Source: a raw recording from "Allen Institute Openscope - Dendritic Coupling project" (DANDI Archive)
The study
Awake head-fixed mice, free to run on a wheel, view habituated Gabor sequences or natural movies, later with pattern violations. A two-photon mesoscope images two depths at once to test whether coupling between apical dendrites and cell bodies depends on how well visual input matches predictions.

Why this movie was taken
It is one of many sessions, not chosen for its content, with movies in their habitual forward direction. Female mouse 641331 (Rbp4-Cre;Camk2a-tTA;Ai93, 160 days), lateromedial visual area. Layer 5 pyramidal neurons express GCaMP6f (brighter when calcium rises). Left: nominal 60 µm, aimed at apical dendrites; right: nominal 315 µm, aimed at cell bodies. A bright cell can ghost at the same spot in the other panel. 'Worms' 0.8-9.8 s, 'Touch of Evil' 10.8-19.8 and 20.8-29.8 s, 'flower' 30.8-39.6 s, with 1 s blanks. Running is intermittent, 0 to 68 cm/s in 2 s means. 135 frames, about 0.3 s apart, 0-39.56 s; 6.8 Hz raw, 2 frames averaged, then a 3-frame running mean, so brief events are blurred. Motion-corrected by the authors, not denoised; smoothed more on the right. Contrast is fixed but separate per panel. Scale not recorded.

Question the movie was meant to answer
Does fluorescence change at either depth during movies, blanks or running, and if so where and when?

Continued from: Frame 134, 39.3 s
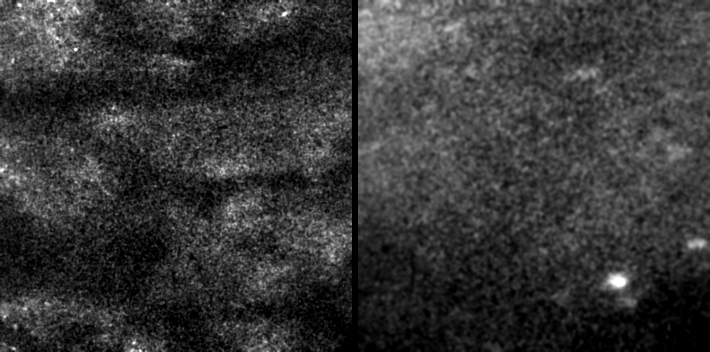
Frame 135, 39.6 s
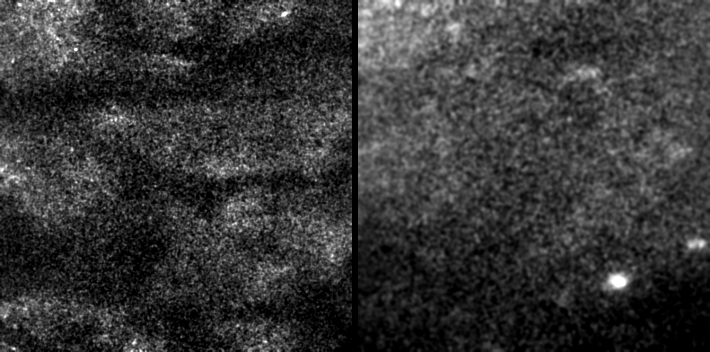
Layer 5 activity shifts only slightly over this last 0.3 s. The low deep structure stays near its maximum, so its calcium has been high for about two seconds, longer than one brief spike burst would usually leave GCaMP6f bright; its neuron probably kept firing, although a clipped display could hide some decay. The deep structure in the upper middle and the small tuft spot near the edge go on brightening. They start together but lie far apart, and the cut-off leaves their course unknown. The far-edge structure holds rather than continuing to fall, and its two lobes could be neighbouring profiles or leftover motion, as the loss of the faint patch below the low structure suggests.

The recording stops as 'flower' ends, so the response to its offset is unseen. Across the movie, fluorescence does change at both depths: in sparse, local events, mostly during films, and in a diffuse signal that sinks in blanks and recovers after each onset. The same tuft segments and the same deep corner structure recur at similar stages of the two 'Touch of Evil' showings, which favours film-locking, but more repeats and a finer running trace would be needed, and no tuft was traced to its soma.

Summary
Layer 5 pyramidal neurons join deep cell bodies to superficial tufts through apical dendrites. Spikes invading the dendrite, or local dendritic spikes, admit calcium and brighten GCaMP6f, which fades as calcium is cleared. Here a few structures took turns above a diffuse haze that rose and fell at both depths together. A deep dendrite-like process rose at 8.0 s and was almost lost by 9.2 s. Two converging tuft branches, probably one neuron's, lit together from 18.3 to 18.9 s and were largely dark by 19.5 s. Several tuft segments flared at 24.2 s, alongside a deep structure whose earlier event, near 22.4 s, had little tuft activity with it. One deep corner structure fired four times, at 5.0, 10.0, 18.9 and 28.0–29.8 s. During 'flower', the far-edge structure flared from 35.4 s and the low one from 37.5 s, staying high to 39.6 s. Depth alone does not show whether the deep structures are somata or thick dendrites. The tuft plane stayed sharp and still; motion blurred the deep plane during fast running, clearly near 26.6 and 39.0 s.

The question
The movie answers this partly. Fluorescence changes at both depths during films: in tuft branches at 5.0, 14.2, 18.3–18.9 and 24.2 s, and in compact deep structures at 16.5, 22.4, 28.0–29.8, 32.5–33.1 and 35.4–39.6 s. Local events in blanks are few: one deep structure peaked at 0.6 s and fired again from 20.4 s, and the corner structure was bright at 10.0 s, but averaging blurs boundaries. Across the whole field, signal sank in every blank and rose within about 1.5 s of all four onsets, by roughly 10% of the displayed level on average. No shifted alignment of the onsets gave as large a rise. It was nearly uniform and shared by both depths, so neuropil activity, arousal and stray light cannot be separated. Running, known only as 2 s means, showed no consistent relation: the tuft events of 14.2, 18.6 and 24.2 s came at 0, 22 and 15 cm/s, and whole-field signal did not follow speed. Strong deep cells left weak ghosts in the tuft plane. No tuft was traced to its cell body, so coupling stays untested.

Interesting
First, the same few tuft segments brightened 3.4 s into both 'Touch of Evil' showings (14.2 and 24.2 s), and the deep corner structure fired about 7–9 s into both. A repeated image feature might drive them. Confidence is moderate for the tufts, because few of those sites lit at other times, and low for the corner cell, which also fired elsewhere. The large tuft event of 18.6 s did not recur. Many repeats, with running regressed out, would test it.

Second, the far-edge and low deep structures were often visible at rest (both at 20.1 s), then held calcium high for two seconds or more. They could be cells with high baseline indicator that fire in sustained bursts. I am confident of the long signals and unsure of the cause; unclipped traces with simultaneous electrical recording would test it.

Third, the tuft signals of 24.2 s were almost gone by 24.8 s, while a deep structure lasted to 26.0 s, and several deep events had no visible tuft partner. In primary visual cortex about 40% of layer 5 somatic events fade before reaching the tuft (PMC6974354), but different cells may simply be involved here. Sparse labelling, with one neuron traced and imaged at both depths, would separate these.

